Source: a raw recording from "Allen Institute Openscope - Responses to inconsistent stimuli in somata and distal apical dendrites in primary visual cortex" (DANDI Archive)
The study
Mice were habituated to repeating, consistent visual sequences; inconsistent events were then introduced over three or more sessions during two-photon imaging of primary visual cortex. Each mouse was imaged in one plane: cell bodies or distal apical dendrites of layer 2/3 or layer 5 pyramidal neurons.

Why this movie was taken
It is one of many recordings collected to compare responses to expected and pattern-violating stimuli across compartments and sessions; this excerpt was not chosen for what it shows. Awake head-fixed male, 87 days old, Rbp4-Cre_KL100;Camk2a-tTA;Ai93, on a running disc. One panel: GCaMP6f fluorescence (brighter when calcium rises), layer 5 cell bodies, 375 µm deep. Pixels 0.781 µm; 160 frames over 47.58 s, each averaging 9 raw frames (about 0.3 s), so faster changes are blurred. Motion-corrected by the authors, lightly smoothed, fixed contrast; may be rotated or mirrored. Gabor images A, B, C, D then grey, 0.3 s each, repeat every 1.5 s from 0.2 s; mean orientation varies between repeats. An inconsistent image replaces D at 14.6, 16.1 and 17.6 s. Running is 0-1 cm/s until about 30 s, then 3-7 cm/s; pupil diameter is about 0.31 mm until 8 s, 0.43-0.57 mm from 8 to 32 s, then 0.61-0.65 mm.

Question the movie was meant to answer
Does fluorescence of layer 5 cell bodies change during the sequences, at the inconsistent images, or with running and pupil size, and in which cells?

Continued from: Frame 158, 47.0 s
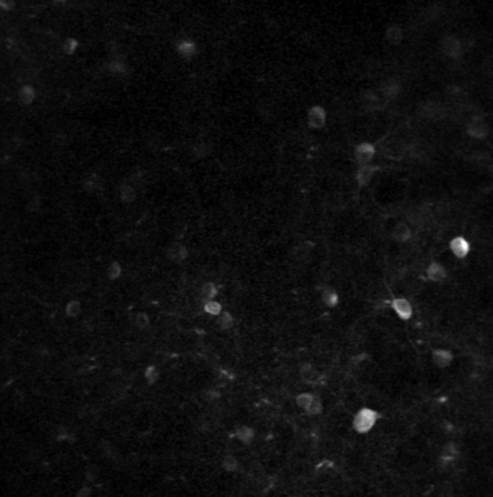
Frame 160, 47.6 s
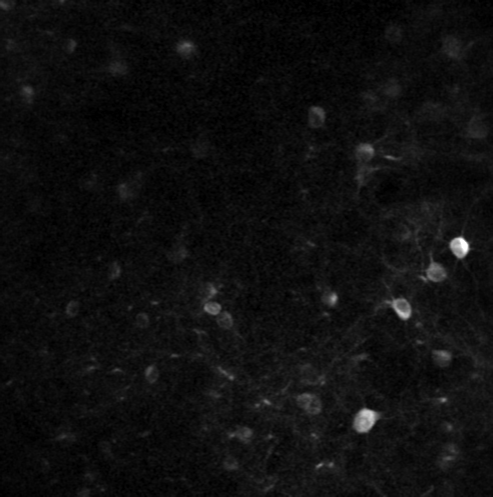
The right-edge layer 5 neuron starts its next late-sequence response. Its soma dims to 47.3 s, then is brighter by more than a third at 47.6 s, around the start of D, with thin dendrites returning above and below. The movie ends before grey, so how strong this response becomes is unknown.

Its dimmer neighbour probably fires too: by 47.6 s its soma rises by over 40%, more than at any earlier time, and a thick process above it and branches to its left light up. The neurite beside it seen at 35.0 s could be its own, but this soma hardly rose when that neurite was brightest at 26.6 s, so an out-of-plane owner remains likelier. Long oblique dendrites below the ring-shaped neuron also appear while its soma hardly changes, so their owner is unclear. Changed outlines in the touching pair suggest a small focus shift.

The tapering neuron stays bright without a new burst, and most somata remain steady. Overall, activity is sparse: the right-edge cell answers late in almost every sequence once the pupil first widens, and stays brighter between responses during running, while no cell responds clearly to all three replacements.

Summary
Layer 5 pyramidal neurons combine visual, feedback and arousal-related inputs and send spikes out of visual cortex. Spikes admit calcium, which GCaMP6f reports. Activity here was sparse: most somata held nearly steady while a few fired bursts, probably of several spikes, lighting soma and dendrites together as backpropagation would predict.

The right-edge neuron fired around D and early grey. It responded on two of the first five repeats (3.0 and 7.5 s), then on 22 of the 23 consistent repeats that began their D from 8.6 to 46.1 s, failing clearly only near 26.6 s; its responses varied from about a quarter to threefold. The large tapering neuron burst modestly at 8.7, 13.5 and 20.9 s, then strongly during running (34.1, 37.7, 41.6 and 44.6 s), mostly late in the sequence. The ring-shaped neuron burst at 4.2 and 43.4 s, both around D, and was otherwise mostly steady. A left soma fired at 26.0, 35.0 and 45.5 s, early in the sequence. After bursts, dendrites usually dimmed within about a second, while somata recovered more slowly.

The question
The movie answers partly. Fluorescence does follow the sequences, most clearly in the right-edge neuron, whose steep rises all fell between C and the end of grey. Weaker modulation at the sequence rate appeared at about a third of 90 measured spots, against 2 of 90 in the same mouse watching continuous flow, so small sequence-locked responses are more widespread than the bursts.

Three replacements evoked no population-wide response. One cell of a touching pair is the best candidate for a violation response: it nearly doubled after the first, rose again more weakly after the second and was flat at all other times, but did not respond to the third. The right-edge neuron responded little to the first two and strongly to the third, when upper-left somata also brightened. No cell answered all three.

The right-edge neuron became regular around the first pupil widening at about 8 s, more than 20 s before running. What running and the wider pupil add is a higher level: it and the tapering neuron stayed brighter between bursts (33.8, 41.0 and 47.6 s) than at 0.0 or 17.1 s. One bout cannot separate the two, clipped pixels hide the largest peaks, and varying orientation and 0.3 s averaging limit conclusions about tuning. In other V1 layer 5 recordings, locomotion also raises activity (PMC6974354).

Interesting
1. The tapering neuron led the right-edge neuron at 8.7–9.0, 33.8–34.4, 41.3–41.9 and 44.6–44.9 s, but the two rose together at 13.5 and 20.9 s and the order reversed at 37.4–37.7 s. They may prefer different sequence phases or share a drive with variable delays; a synaptic link is not shown. Confidence in the order is moderate, in the cause low. Shuffled image order, faster imaging and paired recording would test this.

2. Dendrites sometimes lit without a visible somatic rise, repeatedly and with the same branches: beside the right-edge neuron's neighbour (8.7, 26.6, 34.7 and 42.8 s) and below the left-centre cluster (27.8, 29.9 and 45.5 s). Out-of-plane cells are likely, since only about 1.4% of tuft events in V1 layer 5 neurons lacked a somatic event (PMC6974354), but local dendritic spikes are possible. Confidence in the events is high, in ownership low. Volumetric imaging with sparse labelling would trace the parent cells.

3. Dendritic signal faded before somatic signal, as reported for V1 layer 5 neurons (PMC6974354), and repeated bursts left the two most active somata elevated. Calcium may be cleared faster in thin processes and accumulate in somata; continued spiking or indicator kinetics could contribute. Confidence in the mismatch is high, in the mechanism moderate. Fast, unsaturated imaging with simultaneous electrical recording would test it.

